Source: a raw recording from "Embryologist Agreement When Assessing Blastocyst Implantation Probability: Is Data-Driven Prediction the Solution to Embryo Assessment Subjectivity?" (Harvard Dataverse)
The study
The deposit holds 143 time-lapse recordings, each of one human IVF embryo. Its spreadsheets show that embryologists and a model graded the videos for implantation probability, and that three embryologists gave Gardner scores. There are no treatment or control groups. This embryo's grade and outcome are not given.

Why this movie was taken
It is one recording of the collection, not chosen for what it shows, so it may be uneventful. One living embryo lies in a round microwell of a time-lapse incubator (EmbryoScope-type, inferred); the large ring is the well wall. Grey is label-free transmitted light at one focal plane, so parts out of focus may be missed. There are 473 frames, about 15 min apart, from 0.8 to 118.8 h on the instrument's clock (zero inferred to be insemination); frame 100 = 25.5 h, 200 = 50.5 h, 300 = 75.5 h, 400 = 100.5 h. No stimulus is recorded; insemination method, culture conditions and pixel size are unknown. Frames were resampled from 679, so a few repeat; a later part without the embryo was cut. The video is compressed, shrunk and unregistered, with corner labels blanked. Abrupt whole-field shifts in position, focus or brightness are probably from the instrument or dish handling.

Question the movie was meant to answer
How does this embryo change over about five days in culture, and what visible features could be used to assess it?

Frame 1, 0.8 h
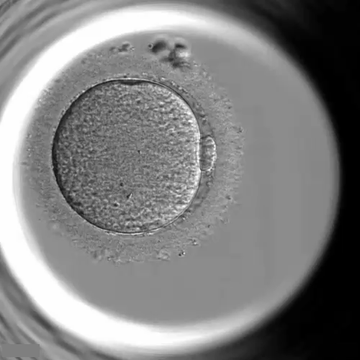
A single human egg, within an hour of presumed insemination, is at the very start of development. The ooplasm is evenly granular, packed with the organelles, mRNA and protein that must support the first divisions, because in human embryos major transcription from the embryo's own genome begins only around the four- to eight-cell stage. Around it lies the zona pellucida, a thick glycoprotein coat that holds the later blastomeres together; its ragged outer border and the small clumps attached nearby are probably leftovers of corona and cumulus cells. The egg fills nearly all the space inside, except where a flattened polar body sits against its slightly indented surface. That is most likely the first polar body, marking an egg arrested at metaphase II or only just released from arrest.

Sperm normally triggers calcium oscillations that complete meiosis, expel a second polar body and allow two pronuclei to form. No pronuclei or clear second polar body are visible, as expected this early, so fertilization cannot yet be judged. The near-absence of cumulus would fit injection (ICSI), but does not prove it.

The recording follows whether and when this cell forms pronuclei, cleaves, compacts and builds a blastocyst, and how evenly and cleanly it does so: the features embryologists grade.

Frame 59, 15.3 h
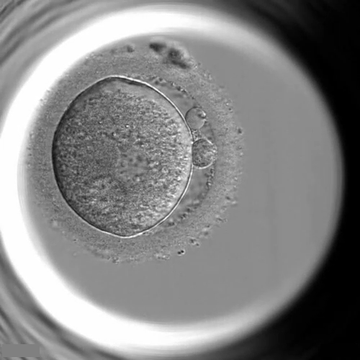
The egg has left meiotic arrest and become a zygote. By 3.3 h a small bulge appeared at its surface beside the existing polar body, and by 8.1 h it was a smooth, separate sphere: almost certainly the second polar body, carrying away one set of sister chromatids. This supports the earlier reading of the first body and shows that the egg was activated. The egg also drew back from the zona, widening the perivitelline space around both polar bodies.

From about 10.6 h a faint round clearing with dark spots appears off centre. By 12.1 h two rounded clearings lie side by side, one near the centre and one closer to the cortex, and from 13.1 h both are pronuclei, each holding dark spots that are probably nucleolar precursor bodies. Two pronuclei and two polar bodies are the signature of normal fertilization, although a third pronucleus outside this focal plane cannot be excluded.

By 15.3 h granules have left the cortex, leaving a clear rim. In other zygotes, microtubules draw mitochondria and other organelles inward around the pronuclei, and that probably explains this halo.

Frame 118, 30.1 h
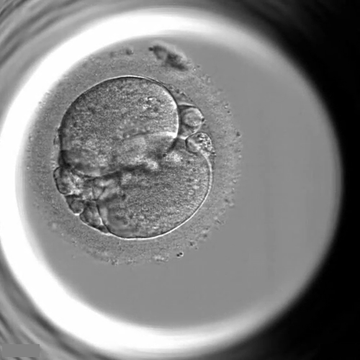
The zygote has completed its first mitosis and is now a two-cell embryo. The two pronuclei with dark nucleolar precursor bodies stay close together, and no third one persists beside them at 20.6–21.1 h, which strengthens the case for normal fertilization. At 21.3 h most of the dark bodies have faded although both outlines remain. By 21.5 h both pronuclei have vanished, the zygote has rounded up and its granules have spread back to the cortex. Presumably the envelopes broke down at mitotic entry, releasing both parental genomes to the spindle, while the microtubule arrays that had gathered organelles were dismantled.

After about three hours of mitosis, cytokinesis produces two blastomeres of similar size between 24.3 and 24.5 h, the furrow ending near the polar bodies. Both times are close to averages for embryos that reach the blastocyst stage, 22.2 and 25.0 h [PMC6955590]. Division also sheds cytoplasmic fragments, mostly at the opposite end of the cleft, and they persist through 30.1 h as the blastomeres round and press together. Unstable cortex during cytokinesis is a likely cause. Even cells favour the embryo; the fragmentation counts against it. No interphase nuclei are clear yet.

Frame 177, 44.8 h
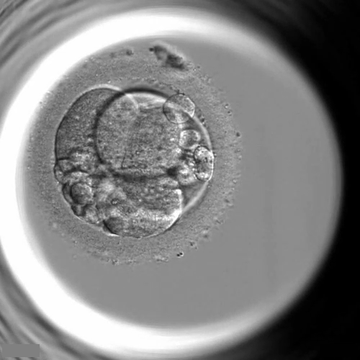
The embryo has completed its second round of cleavage and is now probably at the four-cell stage. Both blastomeres stayed whole through 35.5 h. The upper one divided by 35.8 h, and the lower one followed at about 36.5–37.0 h, drawing away from the zona and leaving a space there. The embryo thus passed through a three-cell stage of only about an hour, which suggests good synchrony. The two-cell stage lasted about 11–12 h, enough for DNA replication and a second mitosis. The overlap, with cell borders visible through the large upper blastomere, fits crossed cleavage planes packing the daughters roughly as a tetrahedron, but one focal plane makes the exact count and their evenness uncertain.

From 37.3 to 44.8 h no further division is evident, as expected of a long interphase running largely on maternal mRNA and protein while embryonic transcription ramps up. Fragments persist opposite the polar bodies. More rounded bodies also lie on the polar-body side, including a clear sphere distinct from about 37.5 h: probably the smooth second polar body displaced by the divisions, or a new fragment. Timely cleavage favours the embryo; persistent fragmentation still counts against it.

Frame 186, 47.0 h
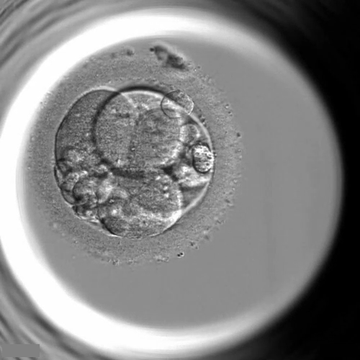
The embryo stays in the interphase of its probable four-cell stage: no furrow forms and no blastomere is replaced by smaller daughters over these two hours. The overlapping borders of the upper blastomeres keep nearly the same arrangement, which suggests settled cell contacts. Such a pause is expected between the second and third cleavages, while the cells replicate DNA and presumably turn more to their own genomes, but neither process, nor a clear nucleus, can be seen here.

The small changes are at the margins. Fragments opposite the polar bodies shift and change outline, probably pushed by slow cortical movements of the blastomeres, with no convincing sign that they are being resorbed. On the polar-body side, the coarsely granular body becomes more compact by 47.0 h; it may be a degenerating polar body, though a tilt could look similar. The lower blastomere shows a few brighter granules and a rounder edge, too little to call the start of mitosis.

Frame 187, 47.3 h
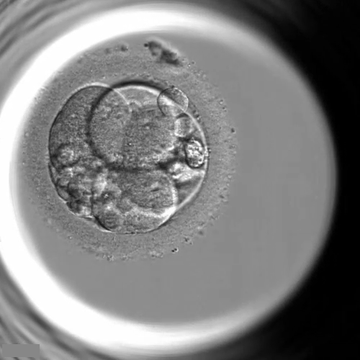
The embryo remains in interphase at its probable four-cell stage. Over this quarter hour no blastomere forms a furrow, rounds up for mitosis or divides, and the upper cells keep the same overlapping borders. The embryo and well moved together, so the displacement is not embryonic movement. Such stability is expected on this timescale: DNA replication and any rise in embryonic transcription would proceed without reshaping the cells, and neither can be seen here.

The fragment beside the upper blastomere, opposite the polar bodies, looks a little rounder and better outlined. Membrane-bound cytoplasm may be rounding up under its own cortical tension, but a slight focus change could do the same. The brighter granules noted in the lower blastomere at 47.0 h are no longer distinct, which further weakens them as a sign of approaching mitosis. Fragmentation is otherwise unchanged, with no clear resorption.

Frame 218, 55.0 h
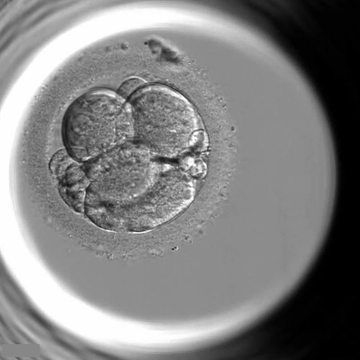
The embryo has probably left its long four-cell interphase and begun its third round of cleavage. The blastomeres kept their overlapping arrangement until about 51.3 h, then the upper-right and lower cells stretched by 52.5 h. By 53.8 h a smaller, rounded cell and new boundaries had appeared, while the large upper-left blastomere still looked whole. By 54.5 h a compact, round cell occupied its place and had pulled away from the zona. This order suggests staggered divisions over roughly 1–3 h, though cell shifting contributes and one plane cannot give the count; five to eight cells is plausible.

The four-cell stage thus lasted about 15–17 h, and the move beyond four cells at about 53 h is rather late: in one group of tested blastocysts the median was 46.5 h for euploid and 49.6 h for aneuploid ones [PMC12477988]. Spindles and actomyosin furrows presumably drove these changes, with daughters repacking afterwards. A round outline in the upper-left cell may be a re-formed nucleus or a vacuole.

Fragments persist opposite the polar bodies. The clear sphere was probably pushed along the zona, now lying between the upper cells. The blastomeres remain distinctly outlined, so compaction has not begun.

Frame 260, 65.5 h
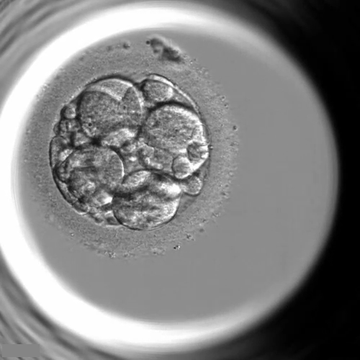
The embryo pushes on through its third round of cleavage, but part of its cytoplasm is now breaking into fragments. The upper-left cell, compact at 55.0 h, is replaced by overlapping outlines from about 56.3 h, so it was probably rounding for mitosis then. Between 56.8 and 58.5 h the large lower cell gives way to smaller cells and a crowd of small bodies on the side opposite the polar bodies. This sudden onset fits blebbing and pinching-off by unstable cortex during division, perhaps with abnormal chromosome segregation, which cannot be seen here. With such large cells still present at 55.0 h, my earlier upper estimate of eight was probably too high.

Change then slows. The upper-right blastomere stays large until about 62 h; by 65.5 h a smaller round cell and several smaller bodies lie there, suggesting late, uneven division or further fragmentation. Cell count is uncertain, since small blastomeres and fragments look alike. Borders remain sharp, without compaction. The small bodies cover roughly a fifth to a quarter of the embryo in this plane at 61–65 h: substantial fragmentation, around the 25% level above which some clinics call an embryo highly fragmented [PMC9271933]. This and the unequal cells now weigh against the embryo.

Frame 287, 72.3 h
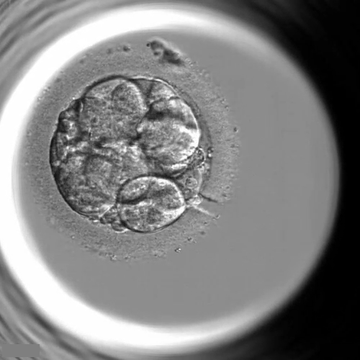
The blastomeres slowly settle against one another, then some begin to reshape quickly, probably entering the next round of division. Until 71.5 h, the upper-left pair stays distinct, while the cells beside it on the right flatten together along a straighter border. From 71.8 to 72.3 h the right-hand cells change form in every quarter hour: they draw back from the zona, new oblique borders cross them at 72.0 h, and a rounder profile remains at 72.3 h. Mitotic rounding and cleavage explain this speed better than the gradual tightening of compaction. The left-hand cells have blurred borders at 72.3 h, but the lower cell stays sharply outlined, so loss of separate outlines is not general.

Between 70.3 and 70.5 h, within one frame interval, a straight-sided channel appears across the zona beside the lower cell. Its shape and abruptness suggest laser-assisted hatching rather than the embryo's own zona thinning, although no procedure is recorded. The neighbouring small round body is deformed toward the inner mouth of the channel, perhaps through collateral damage or outflow. The granular material left against the zona when the right-hand cells withdraw was already pressed between them and the zona, so it is probably an older fragment or degenerating polar body.

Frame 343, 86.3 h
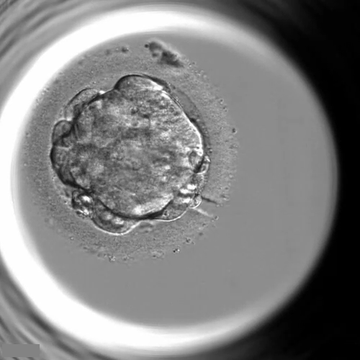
The embryo divides again and then compacts into a morula. Between 72.3 and 77.0 h its large cells give way to smaller ones, including a side-by-side pair replacing the lower cell at about 76 h, so this is probably the fourth round of cleavage. Cell borders are sharp throughout 74.5–79.3 h, so the blastomeres are still only loosely attached.

Crowding increases by 81.5 h, when many outlines remain. Neighbouring cells then flatten together over about three hours: borders are largely lost by 84.0 h, although motion blur exaggerates this, and 86.3 h confirms one smooth-edged mass drawn back from the zona. E-cadherin adhesion and cortical actomyosin tension presumably flatten the cells together, a step toward separating outer trophectoderm from inner cells.

Several rounded bodies stay outside the mass, probably fragments and perhaps excluded blastomeres; in other human embryos, cells excluded from blastocysts often carry abnormal, incomplete chromosome sets [PMC5575028]. Compaction is timely, since embryos that form blastocysts compact at about 90 h on average [PMC6955590], and this favours the embryo despite its fragmentation, but the excluded material reduces the usable cytoplasm. Nothing has visibly herniated through the zona channel.

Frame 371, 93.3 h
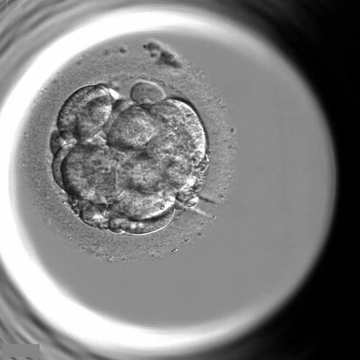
The morula loosens again, so the compaction seen at 86.3 h was not yet stable. At 87.5 h the cells still form one mass, with a small angular crevice inside. By 88.5 h a border splits off cells on the zona-channel side, and at 89.8–91.0 h one remains outside while the main mass spreads against the opposite zona. The crevice seen again at 92.0 h could be a gap between cells or a first pocket of fluid, but no lasting cavity follows. The fastest change comes between 92.0 and 93.3 h, when large, rounded cells regain distinct borders.

Weakened E-cadherin contacts or altered cortical tension, perhaps as cells round for mitosis, probably explain this. The zona channel and outer debris hold position, so the whole embryo did not turn, though its cells may have shifted inside. The clear sphere now exposed beneath the zona may be the one noted earlier. Few, large, uneven cells and unstable compaction count against the embryo, although recompaction remains possible.

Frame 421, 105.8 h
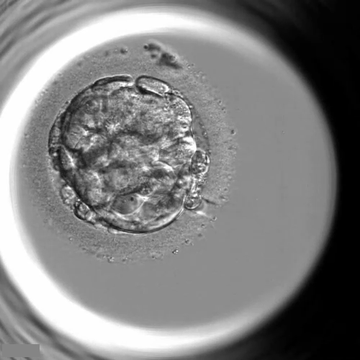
The embryo tightens again, and its cells become smaller and more numerous. The large rounded cells of 93.3 h press together by 95.3 h and form a smoother mass by 97.5 h. By 99.5–101.5 h this has resolved into smaller cells with flat shared borders, so another round of cleavage is likely and the loosening at 93.3 h was probably tied partly to mitosis. Calling the cells few and large now looks premature. At 100.8–101.0 h the main mass briefly draws away from a cell near the channel that holds a clear sphere, possibly a vacuole, so adhesion is still uneven.

The fastest change falls between 103.3 and 103.5 h, when sharp borders give way within one frame interval to a single compact mass drawn back from the zona, presumably through renewed E-cadherin adhesion and cortical tension. By 105.8 h its lower edge is a smooth arc, with a clear, lens-shaped space and stretched-looking borders just inside. This may be early cavitation, with outer cells sealing tight junctions and pumping sodium so that water follows, but a vacuole remains possible and no single cavity or inner cell mass is evident.

Excluded bodies lie flattened between mass and zona. The mass has drawn back on the zona-channel side, so expansion has not begun. Recompaction favours the embryo; the lost cytoplasm still does not.

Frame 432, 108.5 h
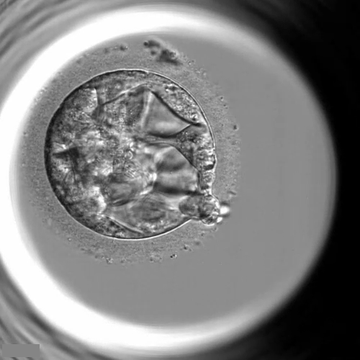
The morula is becoming an early blastocyst: fluid is opening several cavities between its cells. A clear pocket appears on the zona-channel side by 106.8 h and an angular one above it by 107.3 h. Both enlarge fastest from 107.5 to 108.5 h, while a small gap on the opposite side changes little. In other mammalian embryos, Na⁺/K⁺-ATPase pumping draws water through an epithelium sealed by tight junctions. The straight cavity edges suggest cells stretched under tension, and cell bridges still separate the pockets. The lens-shaped space at 105.8 h did not grow into these cavities, so it was weaker evidence of cavitation than I implied.

As the embryo swells, it fills the perivitelline space, flattens excluded bodies against the zona and begins to thin it. By 108.0–108.5 h rounded material protrudes through the channel, probably pushed out by pressure; it may be fragments or trophectoderm. Cavitation by day 5 favours the embryo, but no distinct inner cell mass is yet clear.

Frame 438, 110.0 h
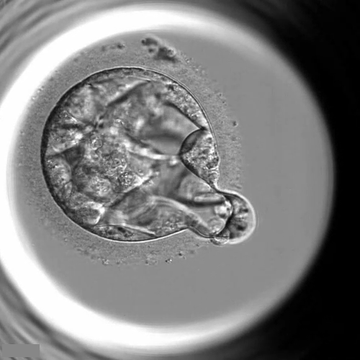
The blastocyst begins hatching through the zona channel while its zona is still largely unthinned. The outer material changes little until 108.8 h, swells abruptly into a smooth-edged bulge by 109.0 h, then grows more steadily. By 110.0 h the lower cavity and its cellular lining taper into the channel behind a granular, rounded cap. This makes herniating trophectoderm likelier than fragments alone, although the cap itself could be a swollen cell or an excluded body pushed ahead. Fluid pressure probably drives tissue through this weak point, whereas natural hatching usually follows greater expansion and zona thinning.

Inside, the cavities keep enlarging. The tissue between them on the channel side retracts into a granular wedge with a smooth, curved face, and its link to the inner cells narrows to a strand, probably stretched by the fluid. The cavities still look separate in this plane. Clustered cells in the middle could contribute to an inner cell mass, but none is yet clearly defined. Progress toward hatching favours the embryo, though the channel probably makes it early.

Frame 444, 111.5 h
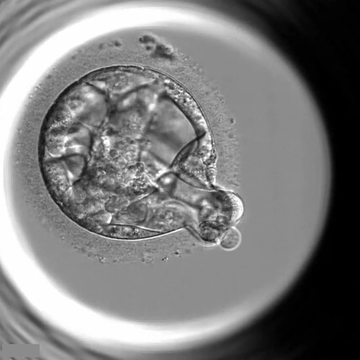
The hatching tissue slips back and then begins to push out again. At 110.3 h the cap is still one rounded mass; by 110.5 h it is two lobes, possibly a trophectoderm cell in cytokinesis, although a burst or fragmenting cap could look similar. Between 110.5 and 110.8 h the fluid-filled neck shortens abruptly and rounded, granular cells crowd the channel. Fluid loss where the epithelium's seal was disturbed, or cell contraction, could explain this. It is local: the embryo still fills the zona and the upper cavity stays open. From 111.3 h the neck lengthens again as the cells are stretched across its tip, probably by renewed fluid pressure. A clear sphere left outside from 110.8 h is probably a bleb or fragment.

Inside, the channel-side wedge extends back toward the central cells, and curved-edged clear spaces become distinct on the opposite side, suggesting further cavitation. A granular central cluster persists, but a compact inner cell mass is still not defined. The outgrowth noted at 110.0 h was therefore not steady progress.

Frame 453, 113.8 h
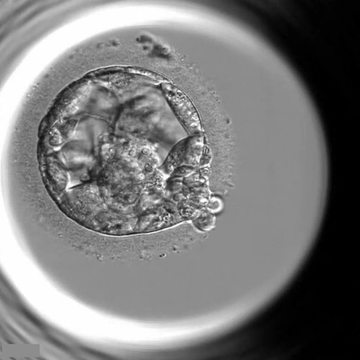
The hatching part of the blastocyst repeatedly fills and collapses instead of advancing. The fluid-filled neck extended at 111.5 h is gone by 111.8 h, with granular, rounded cells crowding the channel. It reopens slightly by 112.3 h, reaches well outside again by 112.8 h, is longest at 113.5 h and collapses once more by 113.8 h. Each collapse takes a quarter hour or less, whereas refilling takes about 1.7 h. Quick loss and slower refilling suggest that pressure breaks a weak epithelial seal, which closes again while ion pumping draws water back; cell contraction may help. Repetition makes the lobed cap a less likely sole cause of the earlier collapse.

Unlike the first retraction, these two collapses relieve the whole embryo. At both 111.8 and 113.8 h outer cells opposite the channel pull slightly away from the zona, and the zona itself springs inward by about 2–3% of its diameter, then stretches again as the embryo refills. The upper cavity stays open but narrows, so the tissue between it and the leaking side does not fully isolate it. Spaces opposite the channel enlarge between the collapses, with thin cell strands between them, and the central cells form a more distinct, rounded cluster, now a plausible inner cell mass. Continued cavitation is encouraging, but hatching is stalled.

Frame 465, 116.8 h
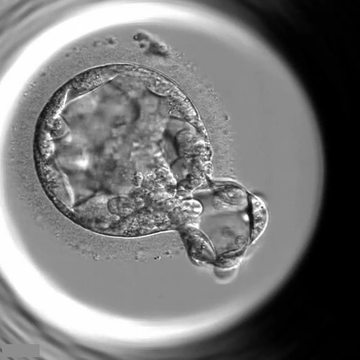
The blastocyst refills after its collapse and pushes its largest and longest-held fluid-filled vesicle so far through the zona channel. The outgrowth is still collapsed at 114.3 h, refills from 114.5 h, balloons fastest between 114.8 and 115.5 h and peaks at about 116.0 h, when it covers roughly twice the area of either earlier peak. Its wall is a ring of stretched cells, which makes herniating trophectoderm very likely. Better sealing, with ion pumping outpacing leakage, probably sustains it for now, although the earlier cycles warn that it may not hold. By 116.8 h those cells look thicker and the vesicle is slightly smaller, perhaps a mild contraction or leak.

Inside, the wedge beside the upper cavity flattens against the wall by 115.3 h, and most partitions disappear, suggesting that the pockets are merging into one blastocoel. From about 116 h wall cells above the channel thicken and bulge into the cavity, possibly rounding for division or relaxing as tension falls. Granular, rounded cells crowd the inner mouth of the channel, narrowing or plugging the link to the vesicle in this plane. The rounded central cluster blurs from 114.8 h and is no longer distinct, through refocusing or rearrangement, weakening it as an inner cell mass. Expansion is encouraging, but the narrow neck could trap cells.

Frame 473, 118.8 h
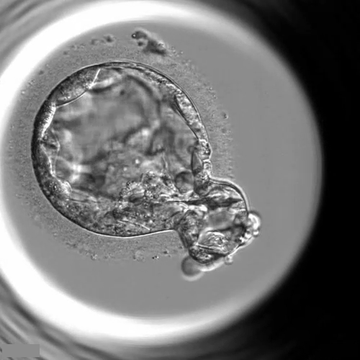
The vesicle collapses after holding for about two hours, so the blastocyst is still in its fill-and-collapse cycle. The vesicle remains inflated at 117.3 h, with little change since 116.8 h, and by 117.5 h its lumen is gone and granular, rounded cells crowd the channel. The loss again reaches the main body: the zona springs inward by nearly 2% of its diameter and outer cells pull slightly off it, while the main cavity stays open. Abrupt loss favours rupture of an epithelial seal over slow deflation, although contraction cannot be excluded. Refilling starts by 118.0 h and is fastest to 118.5 h: the wall cells that had bulged near the channel flatten, the cavity clears and the outgrowth lengthens, still smaller and more cell-filled than before. Ion pumping behind a resealed epithelium probably drives this. Rounded bodies left at the tip are probably blebs or fragments.

Cells drawn taut through the neck by 118.8 h suggest traction on tissue. Granular cells beside the inner mouth could include inner cell mass, but none is clearly defined. The recording ends with an expanding, partly hatching blastocyst: cavitation favours it, while heavy fragmentation, excluded material, an unclear inner cell mass and repeated collapse count against it.

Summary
The human zygote first runs on maternal stores, then its cells adhere, seal into an epithelium and pump fluid. A second polar body appeared by 8.1 h. Two pronuclei were distinct from 13.1 h and gone by 21.5 h. Cleavage gave two cells by 24.5 h, three by 35.8 h and probably four by 37.0 h. A slow, staggered third round (about 52–65 h) shed many fragments, probably from unstable cortex. Further divisions began at about 72 h, and the cells compacted by 86.3 h, leaving some material outside. They loosened by 93.3 h, apparently divided, and recompacted abruptly at 103.3–103.5 h, presumably through E-cadherin adhesion and cortical tension. Cavities opened from 106.8 h and later seemed to merge into a blastocoel, probably filled by ion pumping across sealed trophectoderm. Tissue herniated from about 108 h through a zona channel that had appeared between 70.3 and 70.5 h, probably laser-made. The outgrowth collapsed four times (110.8, 111.8, 113.8, 117.5 h) and refilled each time, ending partly hatched at 118.8 h.

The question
The movie answers this partly. The embryo develops from egg to hatching blastocyst, and the series shows gradable features: pronuclei (12.1–21.3 h), cleavage timing (24.5, 35.8–37.0, about 53 h), fragmentation (present from 24.5 h, about a fifth to a quarter of the section by 61–65 h), compaction and excluded material (86.3 h), cavitation (106.8–110.0 h), and expansion, hatching and collapse (110.0–118.8 h). Timely early cleavage, compaction and cavitation favour it; a late step beyond four cells, fragmentation, unequal cells, unstable compaction and an unclear inner cell mass do not. In other cohorts spontaneous collapse goes with fewer euploid embryos and pregnancies [PMC10546075], but those studies mostly count larger collapses than these. A stretched trophectoderm is visible, but one focal plane prevents exact cell counts or a secure Gardner score. The channel makes hatching a poor measure of natural progress. Without this embryo's grade or outcome, the movie cannot show which features predict implantation.

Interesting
1. The morula compacted, loosened and recompacted (86.3, 93.3, 103.5 h). Mitotic rounding may temporarily weaken adhesion. I am confident of the reversal, less of its cause. Imaging live chromatin and membranes in research-donated embryos would show whether loosening coincides with mitosis.

2. The outgrowth lost its fluid within a quarter hour each time and usually took one to two hours to refill. The first retraction (110.8 h) was local, but at 111.8, 113.8 and 117.5 h the outer cells also left the zona opposite the channel and the zona sprang inward by about 2–3%, so the whole embryo lost pressure. A leaking trophectoderm at the channel is plausible, but contraction could contribute. Fluorescent dextran, junction imaging and myosin or Na⁺/K⁺-ATPase inhibition could separate these, comparing embryos with and without zona opening.

3. Heavy fragmentation at 56.8–65.5 h did not prevent cavitation, and rounded bodies stayed outside the compacted mass; a live birth from another heavily fragmented embryo that set its fragments aside is on record [PMC6077517]. Exclusion might remove abnormal cells, but this is speculative here: the bodies may be anucleate fragments, and some may later have been incorporated unseen. Nuclear staining and separate sequencing of excluded bodies, trophectoderm and inner cells would test it.

